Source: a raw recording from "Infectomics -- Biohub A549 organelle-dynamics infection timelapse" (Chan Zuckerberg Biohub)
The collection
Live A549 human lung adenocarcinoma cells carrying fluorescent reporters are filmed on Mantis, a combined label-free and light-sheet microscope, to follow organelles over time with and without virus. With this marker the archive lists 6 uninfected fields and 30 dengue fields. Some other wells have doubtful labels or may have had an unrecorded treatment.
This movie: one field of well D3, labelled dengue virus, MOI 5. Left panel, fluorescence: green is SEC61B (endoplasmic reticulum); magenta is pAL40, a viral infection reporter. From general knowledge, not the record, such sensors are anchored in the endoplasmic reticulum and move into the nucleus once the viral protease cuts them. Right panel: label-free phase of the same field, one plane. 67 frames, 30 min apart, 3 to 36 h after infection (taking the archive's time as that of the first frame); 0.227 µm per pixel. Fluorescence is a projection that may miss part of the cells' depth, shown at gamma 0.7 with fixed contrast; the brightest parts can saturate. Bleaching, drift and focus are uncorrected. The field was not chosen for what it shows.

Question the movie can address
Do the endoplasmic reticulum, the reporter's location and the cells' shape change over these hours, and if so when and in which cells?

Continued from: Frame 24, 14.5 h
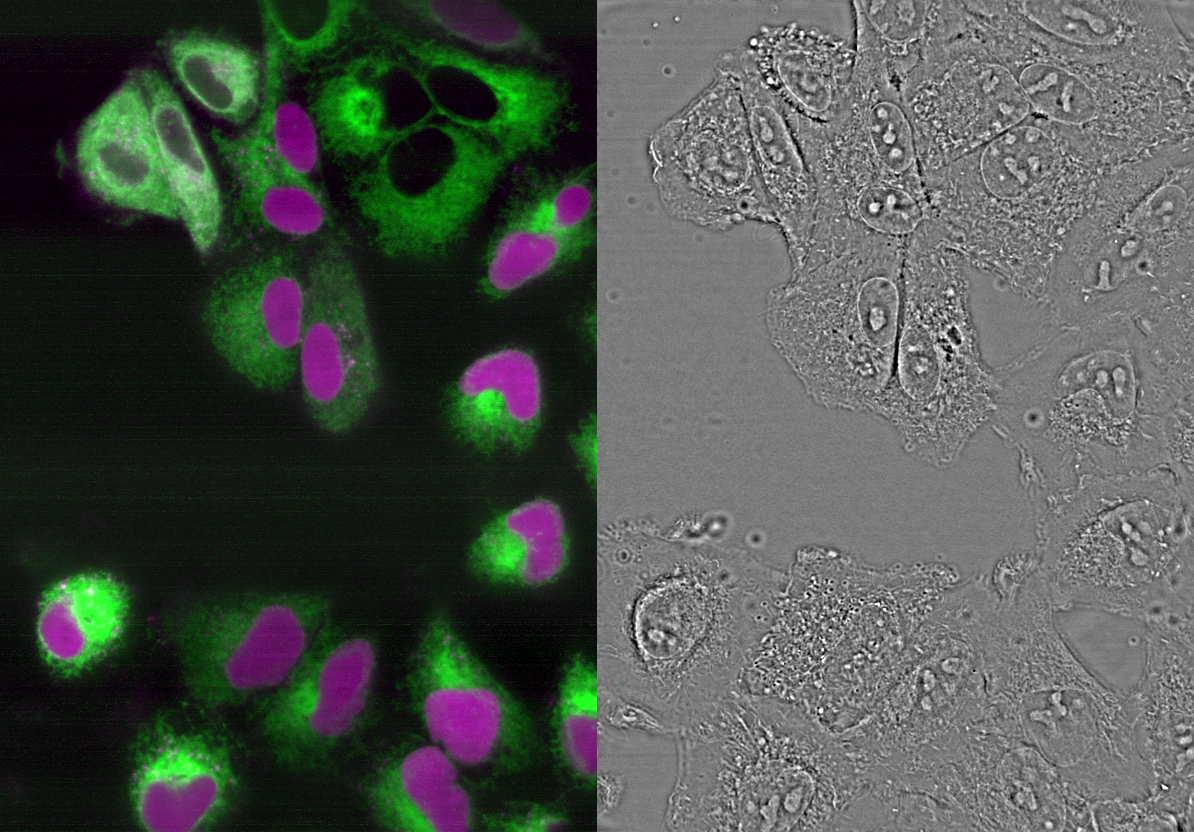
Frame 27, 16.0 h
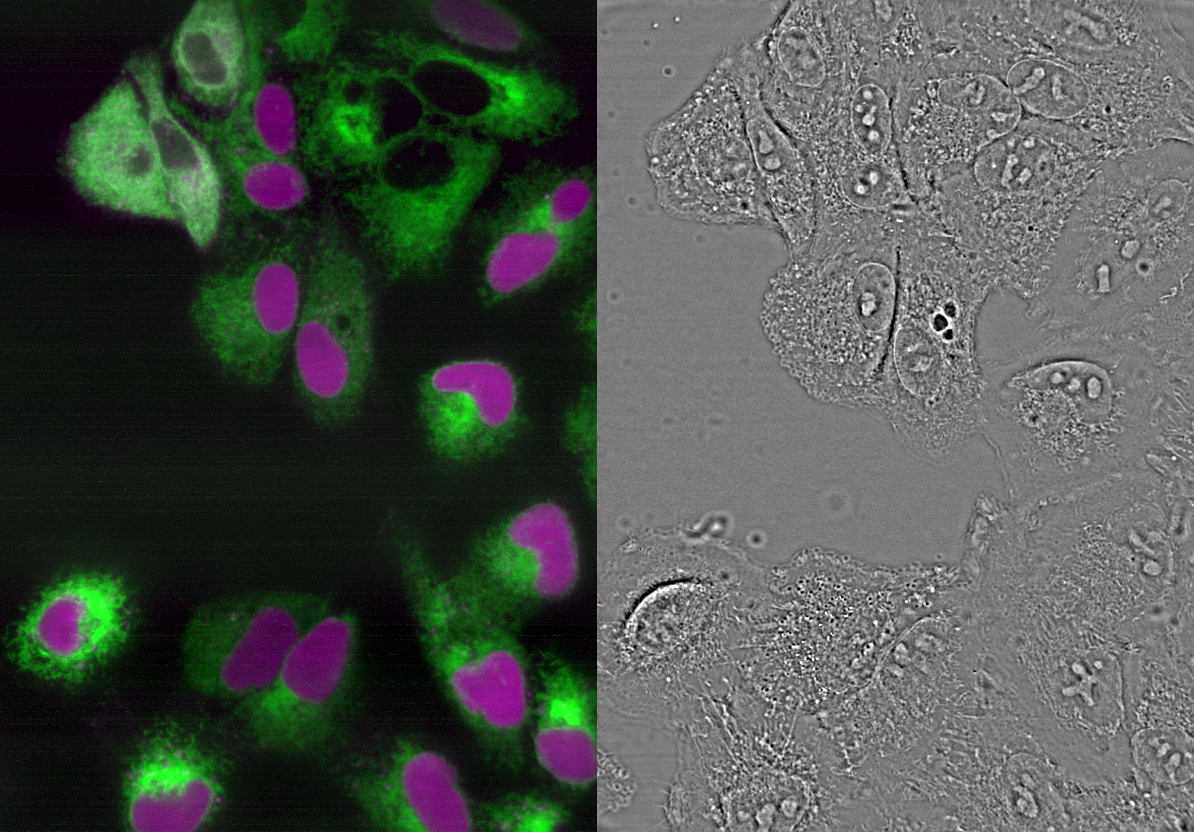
The cells are spreading and closing gaps, and their ER follows. The lower-right cell sends a SEC61B-rich arm into the open space, longest at 16.0 h, with pAL40 puncta inside it, and the triangular gap beside it has closed. As its neighbour with the indented nucleus spreads from 15.5 h, its compact ER cap loosens into a broader network. The focus in the kidney-shaped nucleus's cleft also spreads out, and the lower-left cell's cap redistributes around its nucleus. Such reversible packing fits ER shaped by cell spreading and the centrosome better than a fixed viral compartment, although replication sites could be hidden within it.

pAL40 stays nuclear in most cells it had entered, but the first nucleus to load, the upper of the granule-rich pair, has lost about half its signal since 10 h. Its neighbour keeps its signal, so bleaching alone fits poorly; released reporter is probably being degraded faster than it is replaced. The central pair's right cell loses most of its cytoplasmic puncta while its dark vacuole-like bodies enlarge, leaving a SEC61B-poor spot. The upper-left trio still excludes reporter from its nuclei even as its blebbing cell flattens, so spreading alone does not trigger entry.

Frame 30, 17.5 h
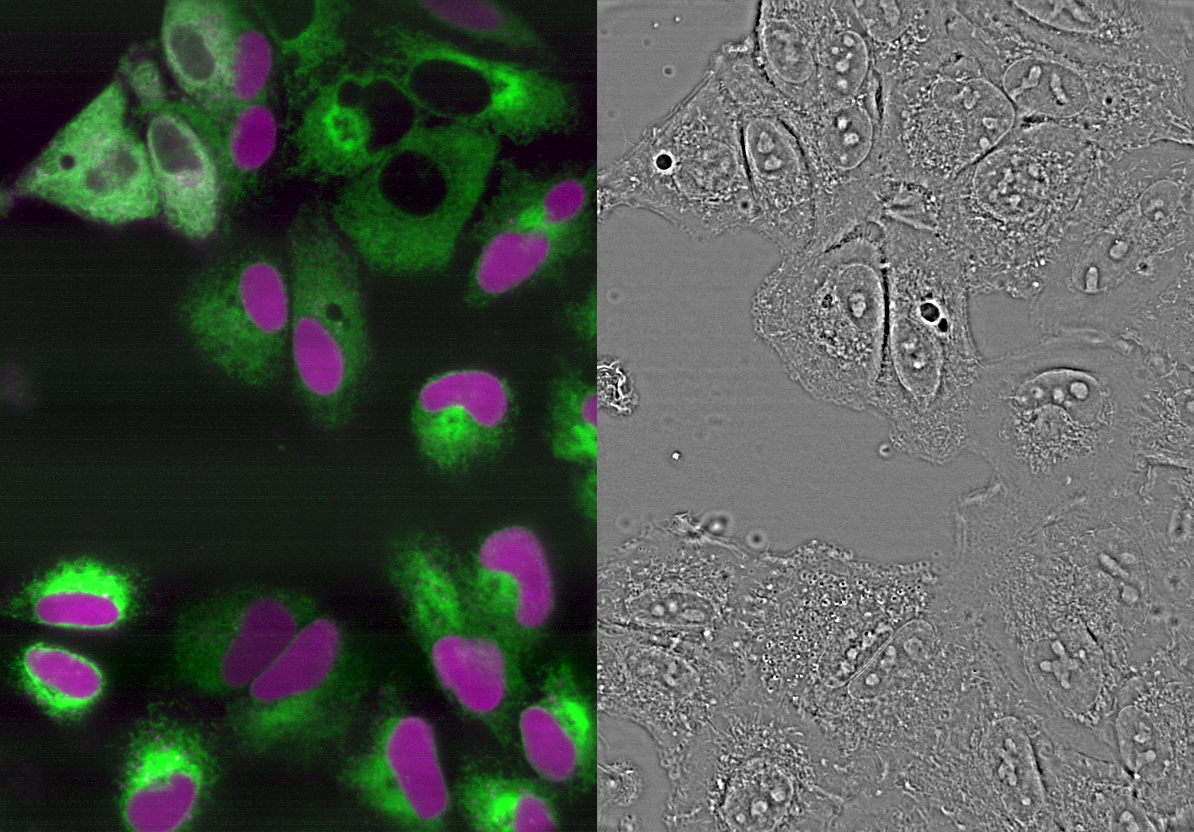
The lower-left cell completed mitosis, and its pAL40 behaved like a soluble, import-competent protein. At 16.5 h the cell was rounded, with SEC61B in curled sheets around an ER-poor centre and its smooth nuclear rim lost. pAL40 reached the retraction fibres, which had little SEC61B, so at least some was no longer tied to the ER. By 17.0 h two daughters had reporter-rich nuclei crossed by SEC61B folds; these nuclei were smooth by 17.5 h. Such fast recapture fits reporter already cleaved before division and re-imported as envelopes closed. It does not show new protease activity, nor exclude basal cleavage. The upper-left trio still keeps its nuclei reporter-poor.

The upper daughter gathers SEC61B on the side away from its sister, supporting post-mitotic, probably centrosome-linked, packing as one source of ER caps.

Elsewhere, the central right cell's dark bodies consolidated into one large and one smaller body, probably by vacuole fusion. The trio's leading cell extended a pointed protrusion and gained a SEC61B-free vacuole.

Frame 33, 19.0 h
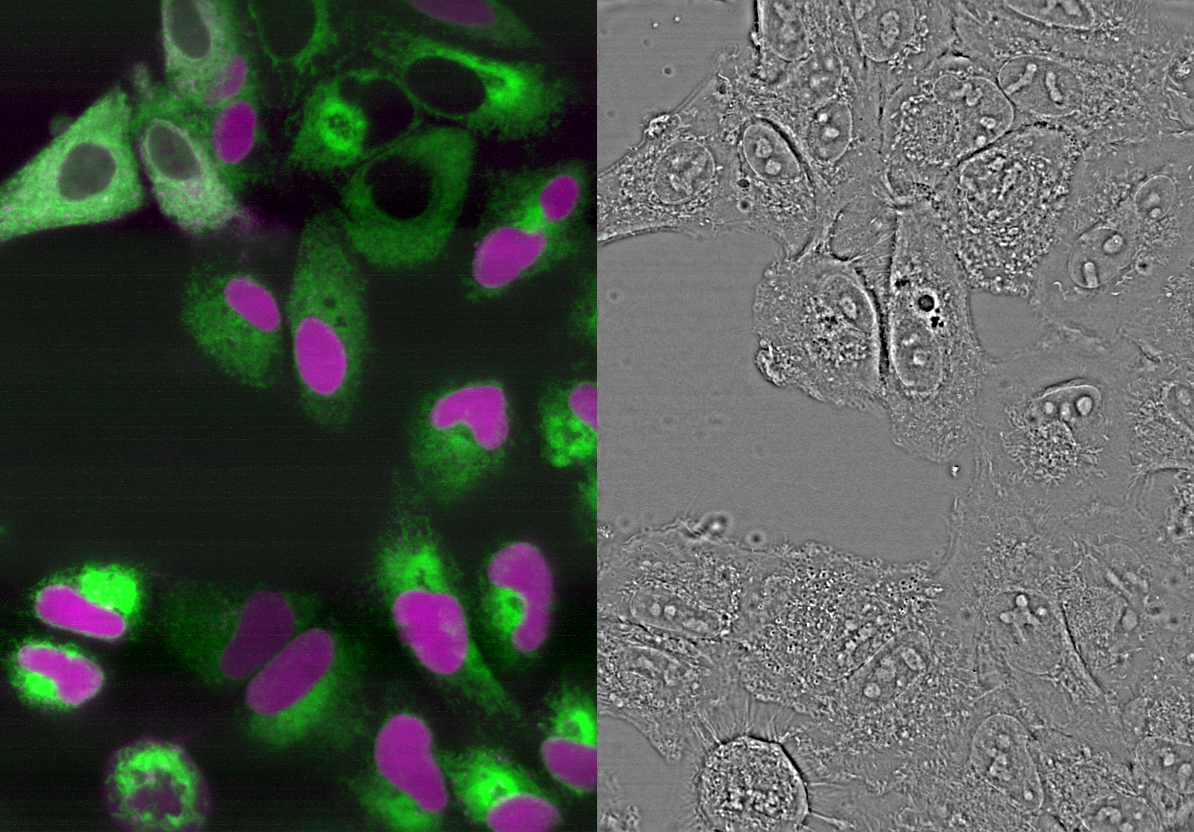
The reporter-rich neighbour below the recent lower-left daughters has entered mitosis, so nuclear pAL40 does not prevent division. It kept a distinct nucleus through 18.5 h. By 19.0 h it is a rounded body held by retraction fibres, with SEC61B packed around an irregular ER-poor centre and pAL40 dispersed out to the periphery. This fits a soluble nuclear pool released at envelope breakdown, as in the earlier division; it is not new cleavage.

The two daughters now have indented nuclei, the lower by 18.0 h and the upper by 18.5 h, as SEC61B gathers into compact masses in the hollows. Probably ER and other organelles regroup around the centrosome and press on the envelope. The kidney-shaped nucleus's ER cap disperses by 18.5 h, while the other indented nucleus, nearer the lower right, gains a tight SEC61B ring around a dark core in its cleft. Opposite changes in neighbouring cells again favour dynamic packing over a fixed viral compartment.

The trio's leading cell elongates and loses its vacuole by 18.5 h, yet all three nuclei stay reporter-poor.

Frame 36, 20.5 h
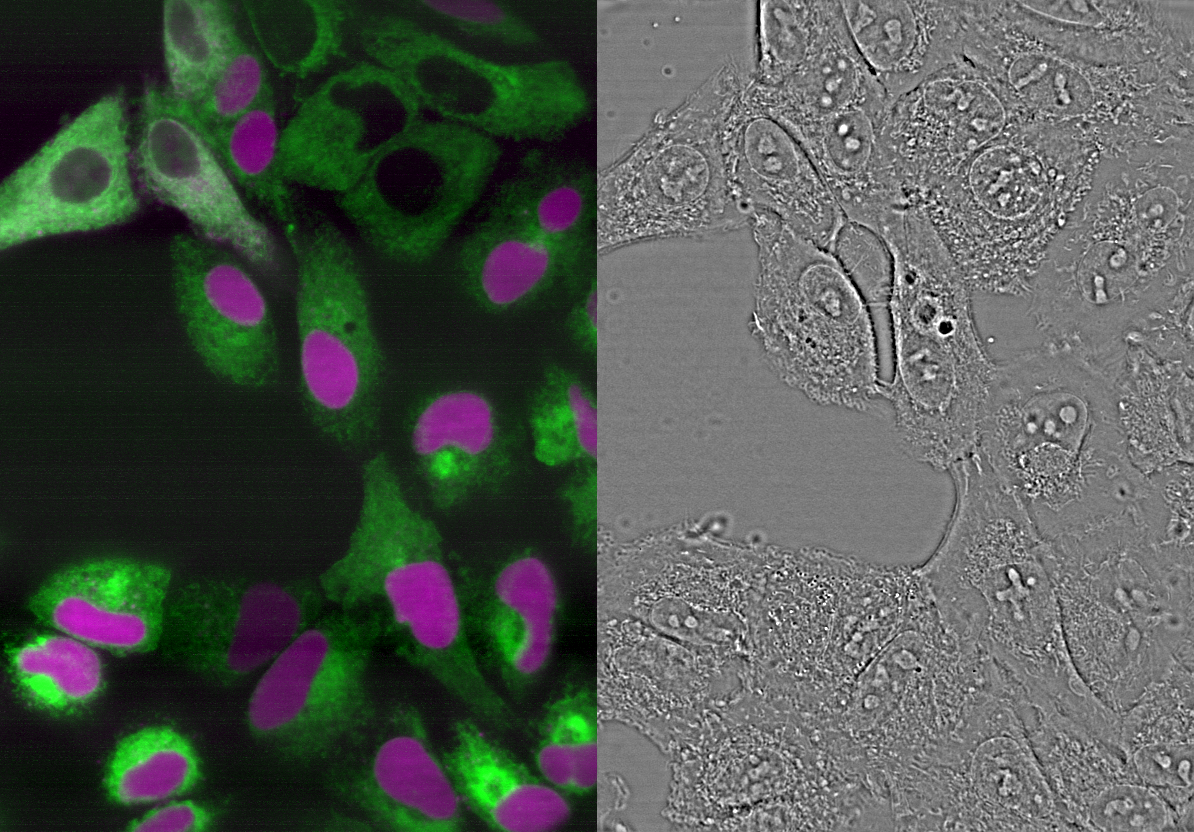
The endoplasmic reticulum (ER) is shifting from packed to spread in several cells. By 20.0 h the upper cluster's SEC61B ring and neighbouring cap have given way to a nearly even distribution reaching the cell margins. The lower-right cell then fills its arm up to a taut, concave edge, and by 20.5 h the upper of the earlier lower-left daughters loosens its mass. ER probably moved outward along microtubules or with spreading cytoplasm. Because the cluster shows little visible pAL40, a viral cause cannot be assigned. A focus change alone fits poorly, since the cell with the heart-shaped nucleus instead gathers a compact ER focus.

The mitotic cell elongated and blebbed at 19.5 h, consistent with anaphase or cytokinesis. By 20.0 h its daughters had reporter-rich nuclei, again fitting rapid re-import of already soluble pAL40.

The central pair's contact opens into a cleft by 20.5 h, probably as adhesion yields to tension. The trio's leading cell tapers further, yet its nuclei remain reporter-poor.

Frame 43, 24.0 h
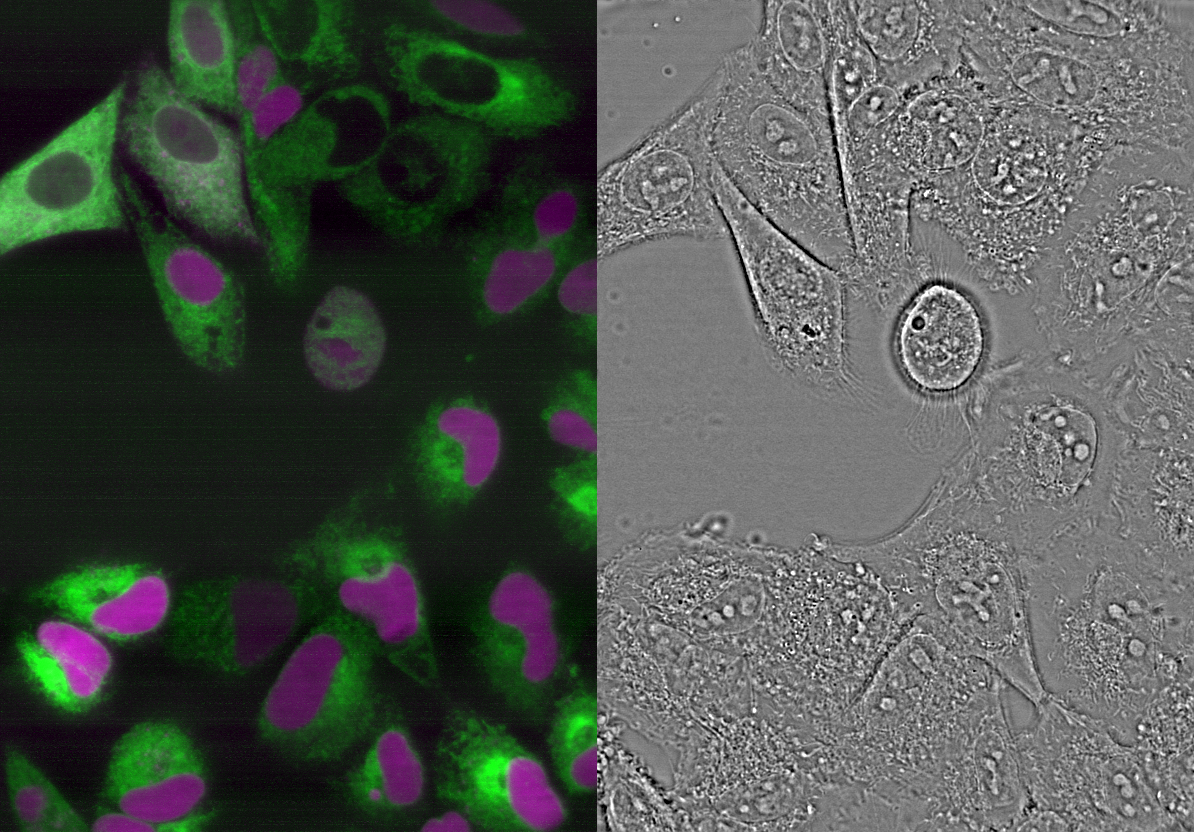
PAL40 is now entering nuclei in the upper-left trio that had long excluded it. The upper cell's nucleus brightens from about 22.5–23 h without dividing, while the middle cell's shows only a slight gain and the leftmost stays reporter-poor. This favours lagging protease activity over absence of infection in at least the upper cell, although slow basal leakage could also produce it.

The central pair's right cell is entering mitosis. At 23.0 h its nucleus is smooth and reporter-rich; by 23.5 h the cell has contracted and pAL40 spills into the cytoplasm while a nuclear outline persists, probably marking early envelope permeabilisation. By 24.0 h it is round, with retraction fibres, an irregular ER-poor centre and a retained vacuole. A lower cell contracted and dispersed its reporter by 21.5 h without fully rounding. By 22.0 h a folded, reporter-rich nucleus was already reforming, and by 22.5 h it was compact beside a small pAL40-filled satellite, probably a micronucleus. Such rapid filling again fits re-import.

The lower-right cell's ER reverses its spreading: SEC61B thins in the arm and gathers as a ring beside the increasingly indented nucleus from 22.5–23 h, while much of the concave margin persists, so ER packing does not require whole-cell rounding.

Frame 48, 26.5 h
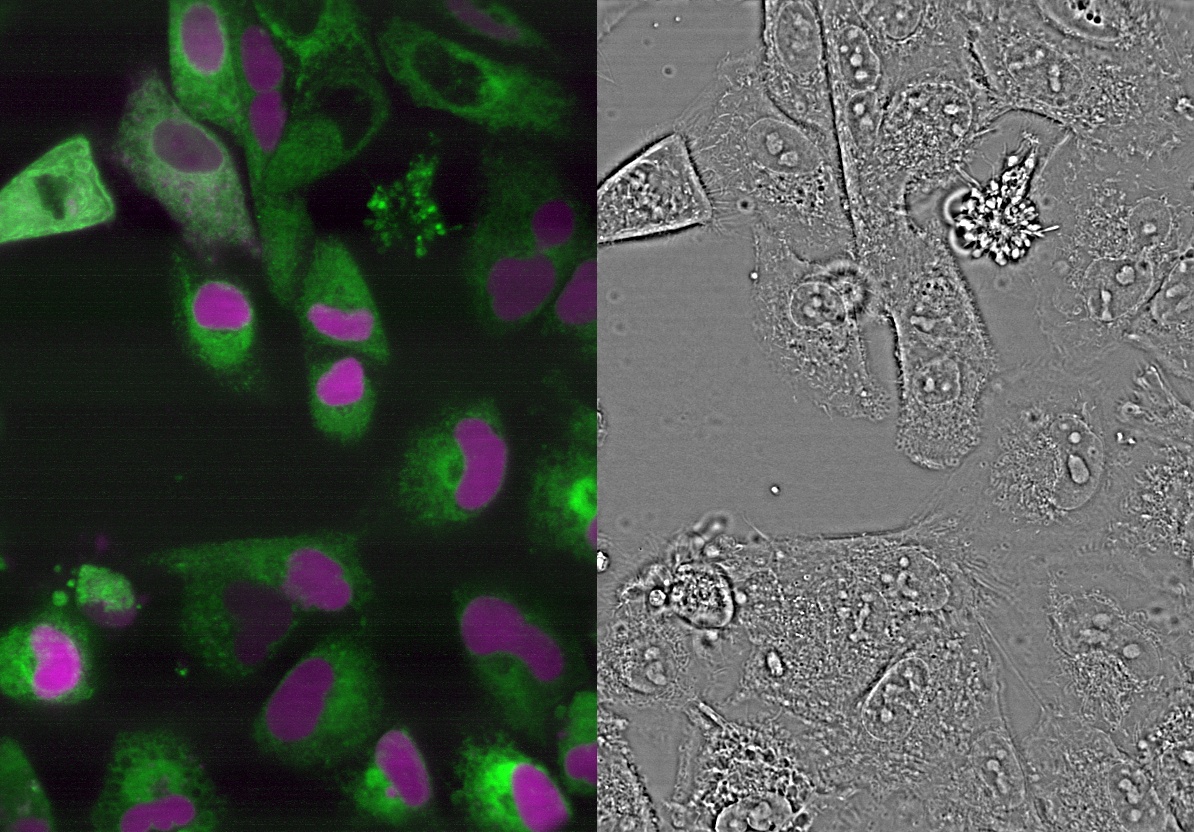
Two cells died abruptly, the first clear deaths I have followed here. The upper of the earlier lower-left daughters was intact at 24.5 h but a shrunken, blebbing body by 25.0 h, with SEC61B condensed and most nuclear pAL40 lost. An upper-cluster cell had dimmed with bright ER specks by 25.0 h and collapsed into SEC61B-rich fragments by 25.5 h. Both resemble apoptosis. Dengue stress could cause it, but the second cell had no visible reporter, so death does not track pAL40 entry here.

A reporter-positive cell below the lower-left daughters is filling with vacuoles. Its cytoplasm coarsens from 24.5 h, and by 26.5 h SEC61B outlines round, ER-poor spaces while the nucleus is pinched. Dilated ER or swollen endosomes could produce this, and infection stress is possible.

The central pair's right cell completed division by 24.5 h. Its left partner rounded and dispersed its reporter, then re-spread by 25.5 h with one pAL40-filled nucleus beside a small round body. That body is probably its sister, still rounded and above the imaged depth, so its reporter cannot be judged. The trio's leftmost cell contracted sharply at 26.5 h and lost its smooth nuclear outline, probably entering mitosis while still reporter-poor. The lower-right cell's ER ring dispersed again as its nucleus rounded out, further evidence for reversible packing.

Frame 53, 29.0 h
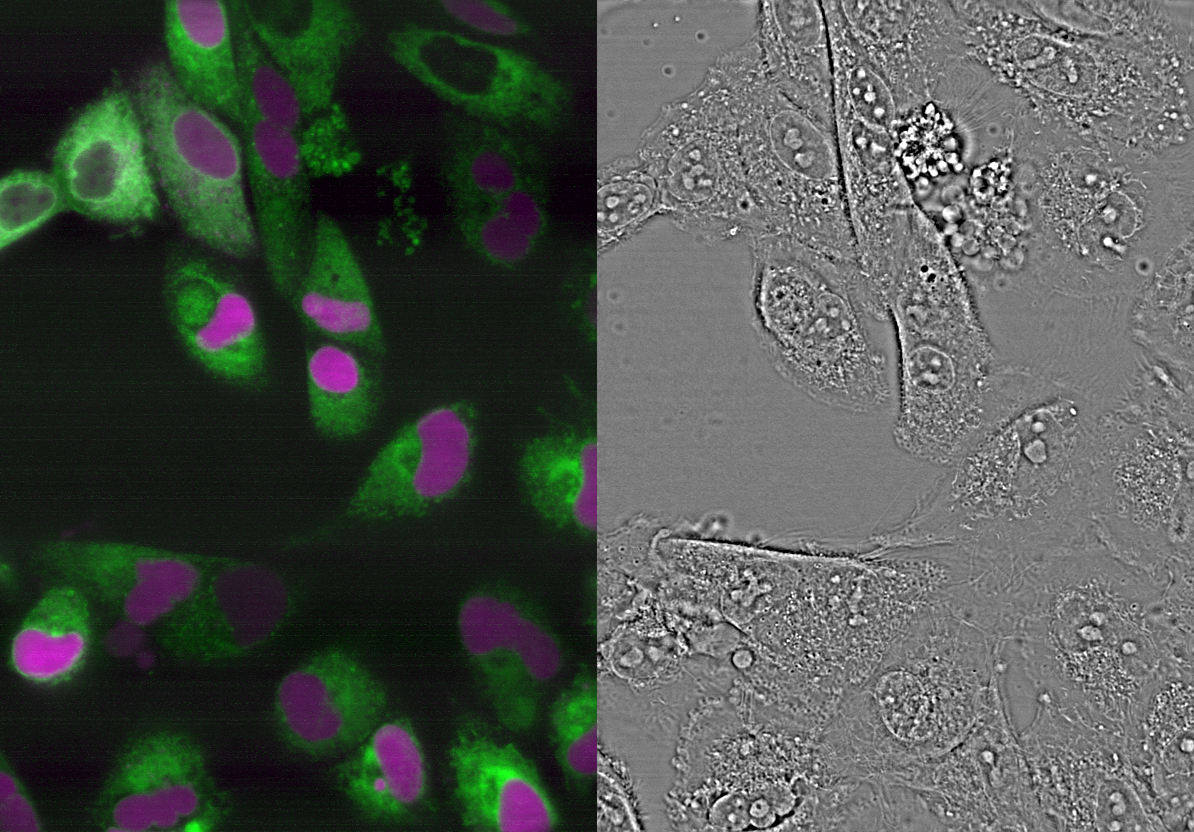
The trio's leftmost cell has divided, and its reporter-poor state survived mitosis. It separated by 27.0 h, and both daughters had rebuilt SEC61B nuclear rims by 27.5 h that still exclude pAL40 at 29.0 h. Envelope reassembly therefore does not load uncleaved reporter, which strengthens the case that rapid post-mitotic refilling elsewhere needs an already soluble pool. The trio's middle nucleus brightens steadily, extending the staggered entry.

Another upper-cluster cell died: it was spread at 28.0 h, contracting by 28.5 h and an apoptotic-looking mass of blebs by 29.0 h. Its nucleus held no obvious pAL40, again separating death from visible reporter entry. The vacuolated lower-left cell instead recovers: its vacuoles are most prominent near 27.0 h and mostly subside by 29.0 h, so this swelling can be reversible.

The central pair's left cell shows a SEC61B-bounded sphere with a pAL40-positive core at 27.0 h, pressing its nucleus into a crescent. It appears close to where the round body sat, so it is probably that sister cell, overlying or enclosed. A crescent host nucleus is typical of entosis (PMC10907354), which mitosis can trigger (PMC5505699). The core's pAL40 fades by 28.5 h while SEC61B fills the sphere, through reporter loss or because the nucleus leaves the imaged depth.

